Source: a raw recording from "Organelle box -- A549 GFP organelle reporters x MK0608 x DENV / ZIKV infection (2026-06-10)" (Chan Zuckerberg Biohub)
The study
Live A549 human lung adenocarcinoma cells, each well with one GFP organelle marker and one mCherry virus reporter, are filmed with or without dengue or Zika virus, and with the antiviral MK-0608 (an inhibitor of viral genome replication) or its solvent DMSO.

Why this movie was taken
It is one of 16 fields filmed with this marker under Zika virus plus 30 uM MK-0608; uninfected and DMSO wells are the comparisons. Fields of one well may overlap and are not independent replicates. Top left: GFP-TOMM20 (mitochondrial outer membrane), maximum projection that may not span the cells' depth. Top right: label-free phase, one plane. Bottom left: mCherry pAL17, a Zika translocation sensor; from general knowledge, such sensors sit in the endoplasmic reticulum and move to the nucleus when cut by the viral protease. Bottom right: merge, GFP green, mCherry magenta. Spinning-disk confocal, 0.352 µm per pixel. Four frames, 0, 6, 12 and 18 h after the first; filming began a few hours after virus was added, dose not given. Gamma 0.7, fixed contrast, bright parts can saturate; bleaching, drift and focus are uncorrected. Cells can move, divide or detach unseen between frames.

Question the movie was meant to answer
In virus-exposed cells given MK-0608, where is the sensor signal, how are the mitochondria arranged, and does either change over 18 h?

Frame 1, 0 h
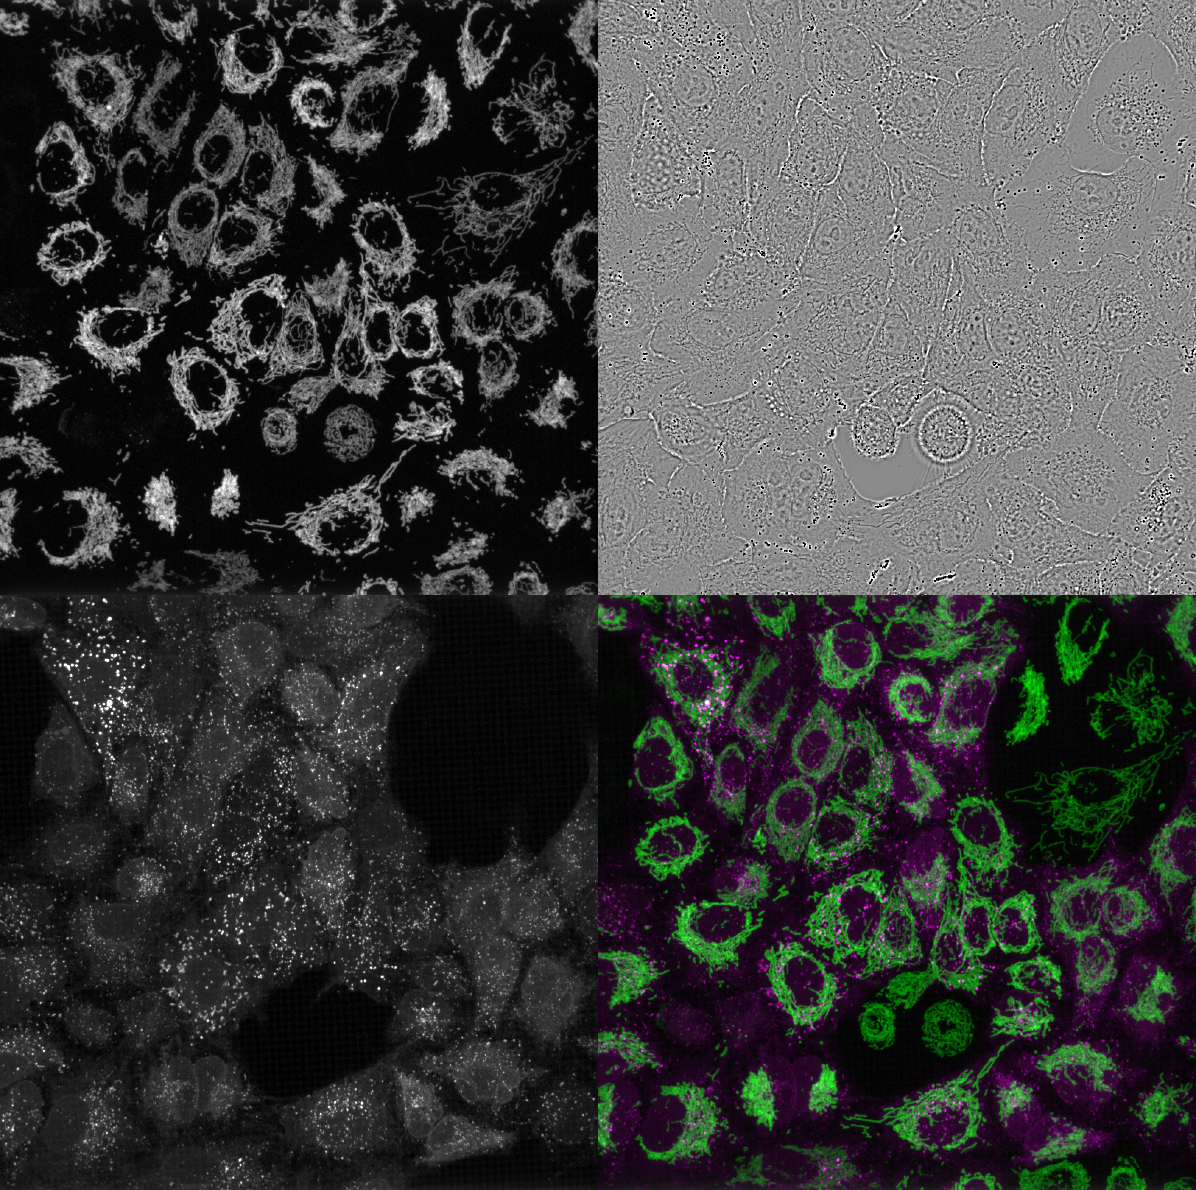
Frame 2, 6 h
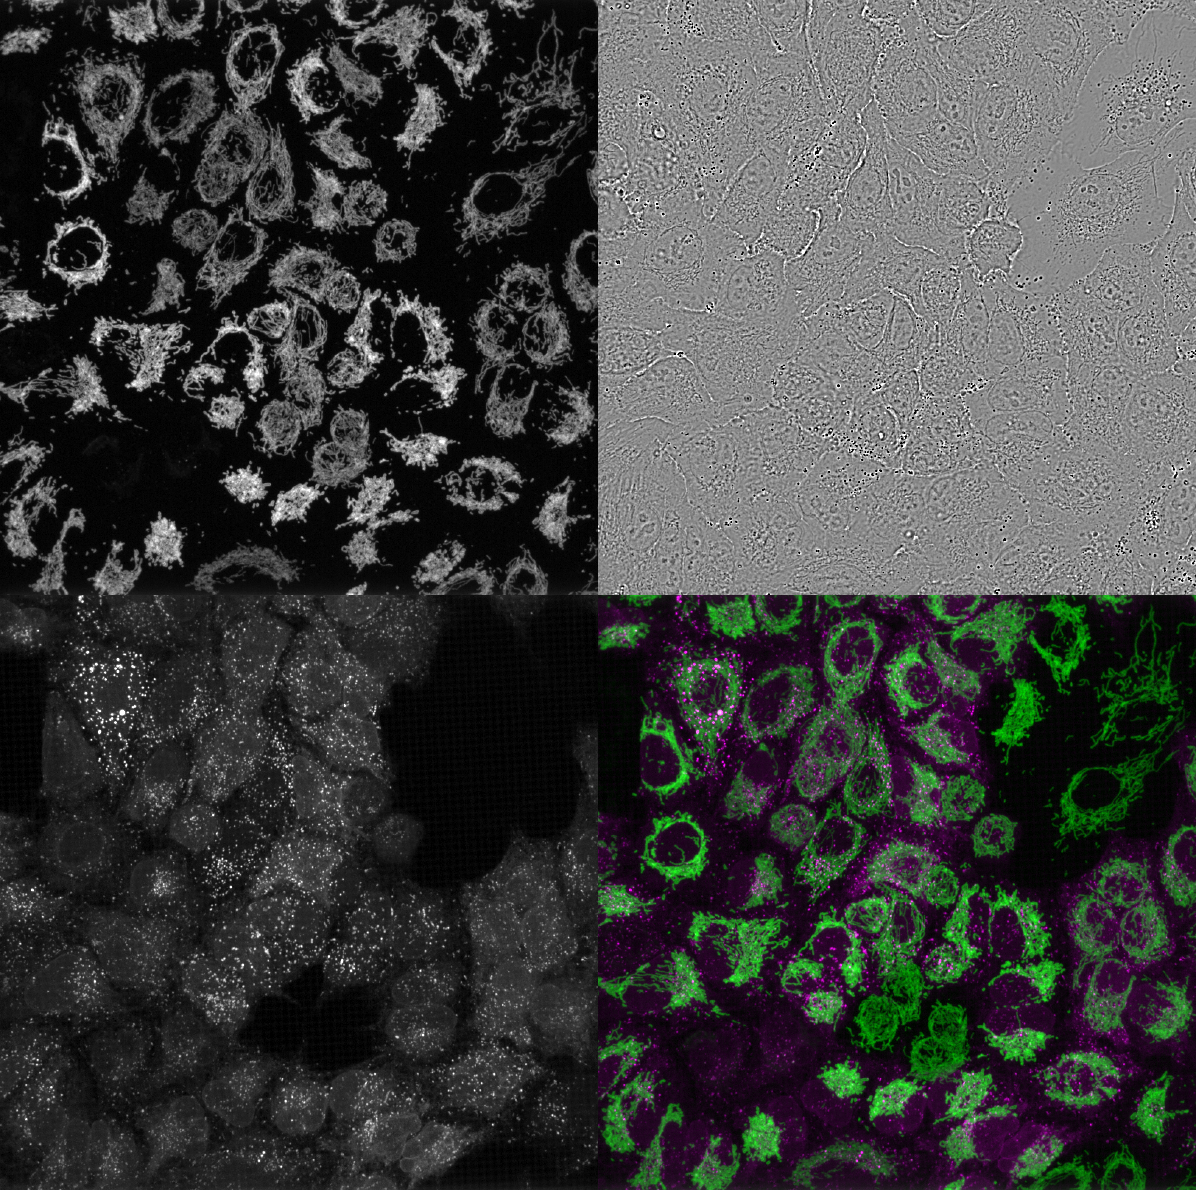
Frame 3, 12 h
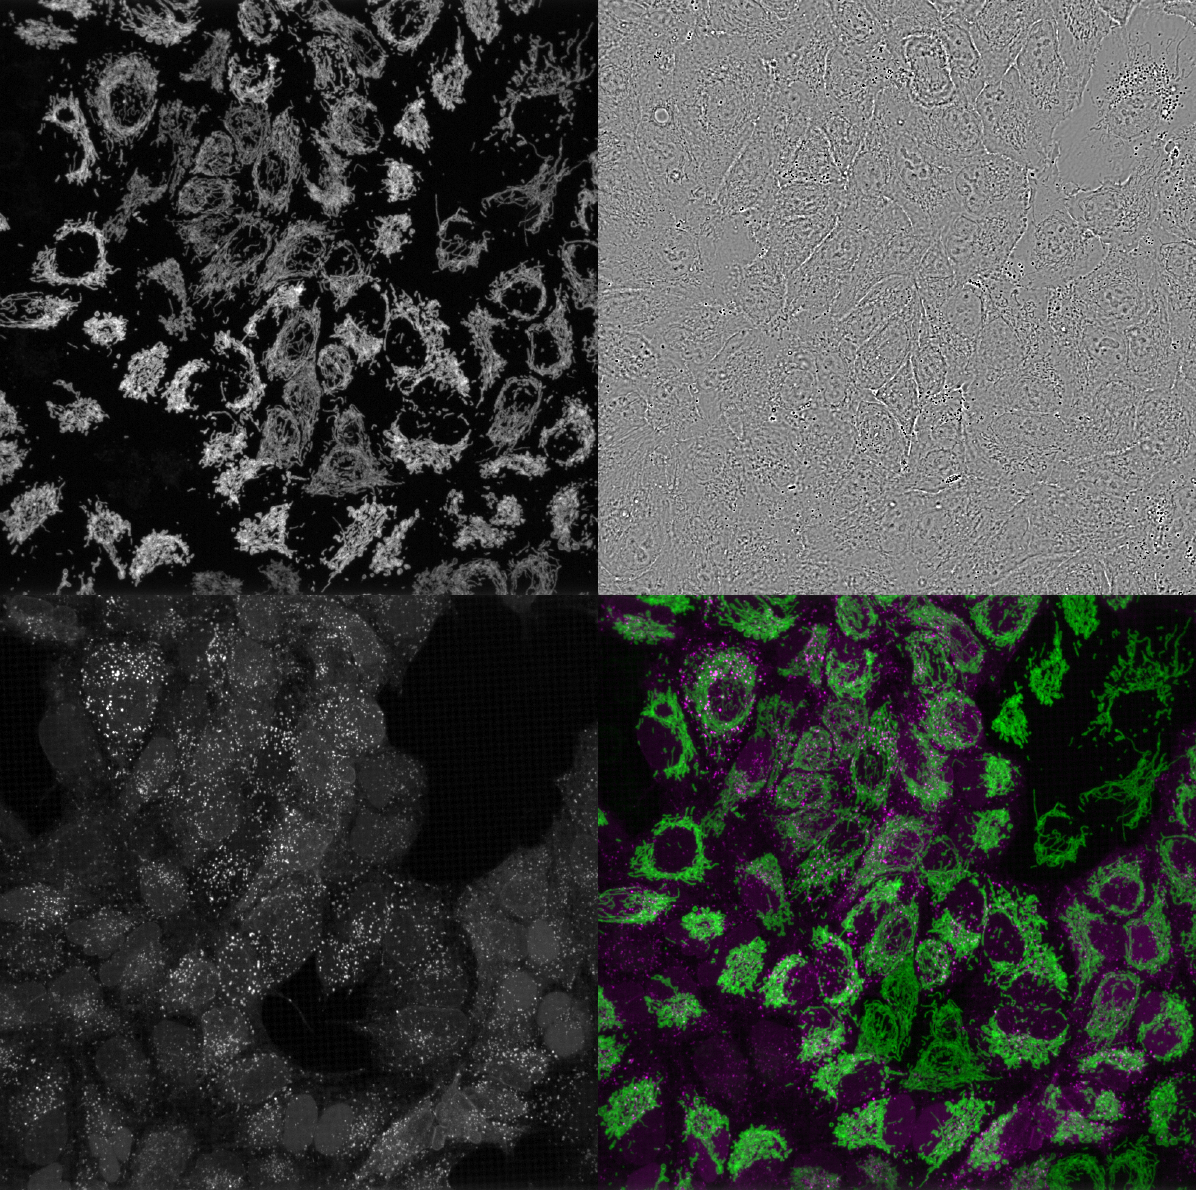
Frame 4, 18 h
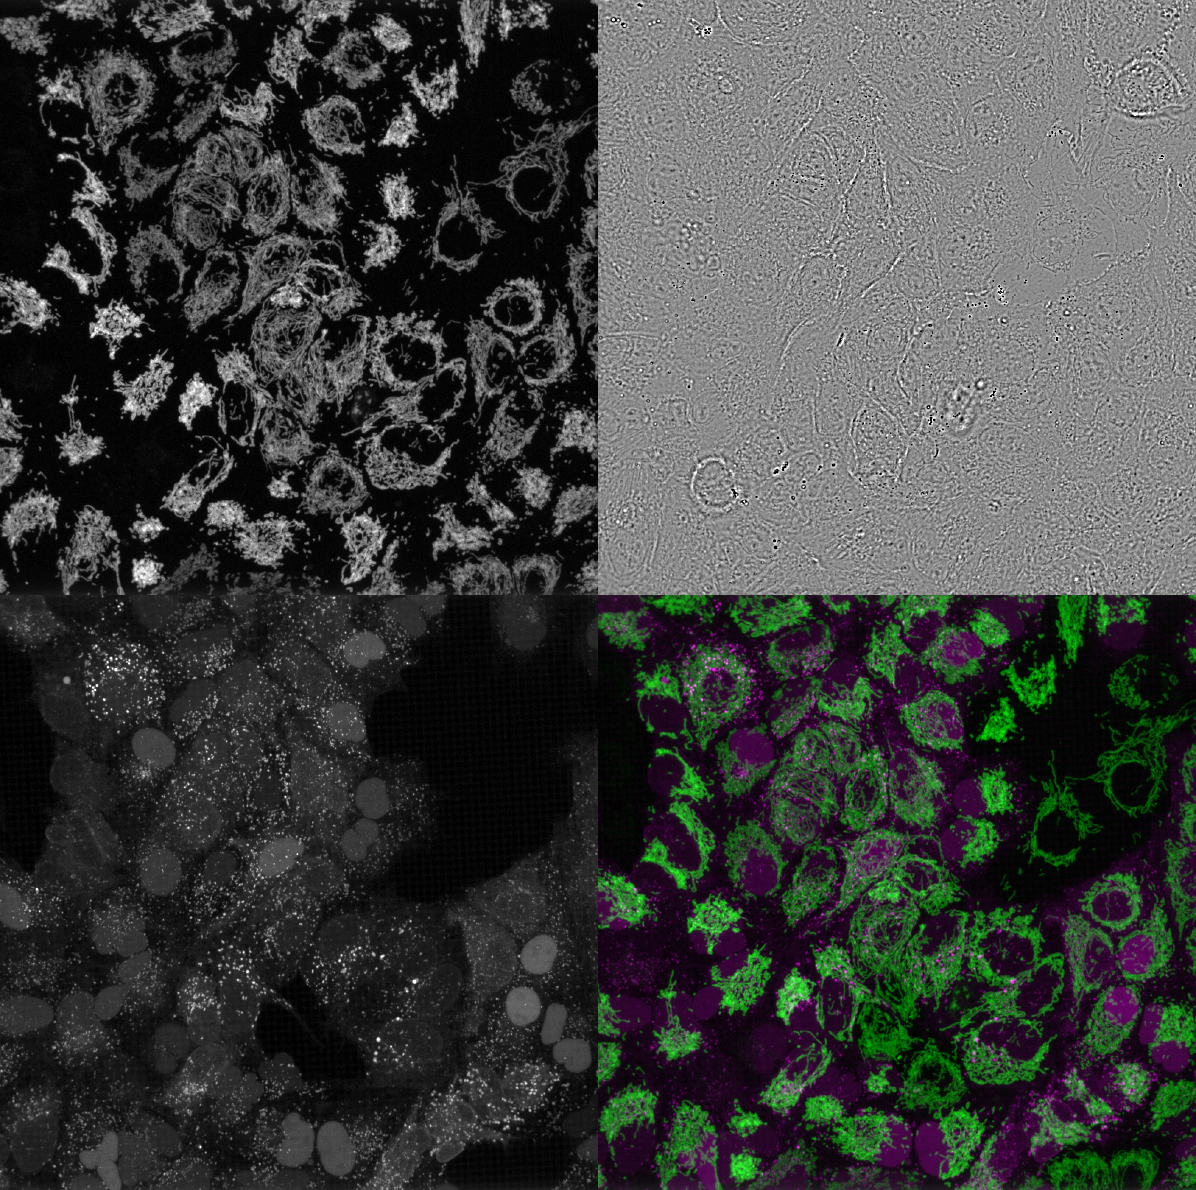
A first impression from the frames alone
Late, patchy nuclear entry of the Zika sensor despite MK-0608. Frames: nuclei are no clearer than their cytoplasm at 0 and 6 h, a few stand out slightly at 12 h, and at least a dozen are smooth and clearly brighter at 18 h, at graded levels, while many neighbours keep only haze and puncta. The notes report no such rise in uninfected wells, and earlier, stronger filling in infected solvent wells. Knowledge: the viral protease should free mCherry from the ER-bound sensor, and a polymerase inhibitor should limit protease supply. Inference: the subset may be cells where slow residual replication finally crosses a protease threshold, cells with more incoming genomes or poor conversion of the drug to its active triphosphate, or cells where protease translated from incoming genomes alone builds up cut product slowly. If the last holds, late sensor signal would not mean failed inhibition.

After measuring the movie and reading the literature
Zika sensor fires late in some drug-treated cells
In Zika-exposed cells given a drug against viral genome copying, about one nucleus in five in this field still fills with the infection sensor, later than in the untreated infected field, which fits ordinary incomplete inhibition although viral replication itself was not measured.

What cannot be tested comes first: nothing here stains viral RNA or protease, there is one well per condition, and dose and drug timing are not given. The cause of the signal is therefore inferred.

What is seen is clear. Zika-exposed A549 cells under MK-0608 start with the sensor as haze and puncta. By 12 h a few nuclei fill smoothly, and by 18 h about 16 of about 76 sensor-carrying nuclei do so, to different degrees. A detector gives 2, 2, 4 and 14 at the four times, a second field of the same well 1, 2, 3 and 10, and an infected solvent field 3, 7, 23 and 23. By eye the solvent field has about 33 of 62 at 18 h. Three of three uninfected fields show no comparable rise, although their background reaches six objects twice. The order of conditions held for all five criteria tried and for a detector-free area measure. In six of six matched nuclei, chosen for being bright, the nucleus gained while its surround lost signal.

Could the processing make this? Shrinking, gamma, fixed contrast and any projection are shared with the uninfected fields, which lack it. Few pixels saturate and the field median barely moves. Projection can lay cytoplasm over a nucleus and hide or add faint signal, so weak grades are uncertain, but not smooth nuclei far brighter than their rings.

The plain reading is incomplete inhibition. Drug-treated fields at 18 h fall between the solvent field at 6 and 12 h, a shift of 6 to 12 h, but four frames cannot tell delay from fewer infected cells. Some measurements are less tidy: at a lower cut-off the second field rises gradually, and per-cell gains (37 to 129 units under drug; -6 to 106 in solvent) do not show whether escaped cells proceed at normal speed. Protease made only from incoming genomes is disfavoured by the late timing, not excluded.

The nearest paper opened, PMC4862633, reports that this compound lowers Zika RNA in Vero by 1.7 log10 at 22 uM and 3.9 log10 at 45 uM or more, so partial effect near 30 uM is plausible; against that, antigen there was almost abolished at 11 uM. A similar reporter enters nuclei from about 8 h in dengue infection (PMC9640912). The record reports no result. What remains new is small: a live, per-cell view of partial drug effect in two fields of one well, and a caution that 30 uM did not fully silence the sensor there.

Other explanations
1. Protease translated from incoming genomes alone, no replication: about 14%. For: a polymerase inhibitor need not stop first translation (general knowledge); graded, late, dimmer signal; D5_6 rises gradually at the low cut-off. Against: bright nuclei stay at background through 6 h and increase mainly between 12 and 18 h. Per-cell slopes do not decide it. Slow build-up with a threshold remains possible.
2. Second-round or late-entering virus as main cause: about 9%; overlaps with the best explanation. For: positive nuclei often lie in neighbouring pairs or groups. Against: bright DMSO nuclei become frequent only by 12 h, leaving little time. Clustering was not tested statistically.
3. Altered nuclear transport or leak without sensor cutting: about 5%. For: NS2B3 is reported to cleave nucleoporins (PMC7354628, abstract). Against: in 6 of 6 matched nuclei the nucleus rises while the surround falls, as for a released nuclear-targeted reporter; leak with accumulation is not formally excluded.
4. Artefact or well difference unrelated to virus: about 2%. Against: absent in 3 of 3 uninfected fields under the same display; C5_12 gives a positive control. With one well per condition a well effect cannot be fully excluded.

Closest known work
Nearest opened: PMC4862633 (passages read): 7-deaza-2'-C-methyladenosine, which is MK-0608 (identity from general knowledge), against Zika in Vero. Same: drug and virus, dose-dependent and partial; RNA down 1.7 log10 at 22 uM and 3.9 log10 at >=45 uM; RNA production starts 10-12 h after infection. Differs, and partly against: antigen was almost completely blocked at 11 uM, below the 30 uM here; Vero, bulk or fixed readout.
PMC9640912 (passages read): FlavER, an ER-anchored, protease-released nuclear reporter; dengue nuclear signal starts at about 8 h, half-maximum about 14 h, no rise in mock; also cut by Zika protease. Same: sensor logic and time scale. Differs: dengue in U2OS; no polymerase inhibitor in the passages read.
Not opened, abstracts only: PMC5697845 (dengue protease-activity sensor), PMC7354628 (nucleoporin cleavage), PMC10223361 (favipiravir activity differs between human cell lines).
Left as new: only the live, per-cell view of partial MK-0608 effect with a Zika protease sensor in A549, in two fields of one well.

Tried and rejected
First detector run gave no output; rewritten. Unfiltered blob counts without a smoothness limit respond to rounded cells and puncta in every condition. Five criteria with duplicates merged were then compared; all kept the order of conditions.
A lag of 'roughly 6 h', my first estimate, was withdrawn: the counts bracket 6-12 h. A claim that escaped cells brighten at the solvent-treated pace was also withdrawn, because it rested on two selected nuclei per condition and two of four DMSO nuclei were flat over that interval.
Not done: statistical test of pairing, tracing of sisters across 6 h gaps, blinded counting, eye-counted denominators for the other fields or times. Searches on cell-dependent drug conversion and on incoming-genome translation under a polymerase inhibitor found no direct match.

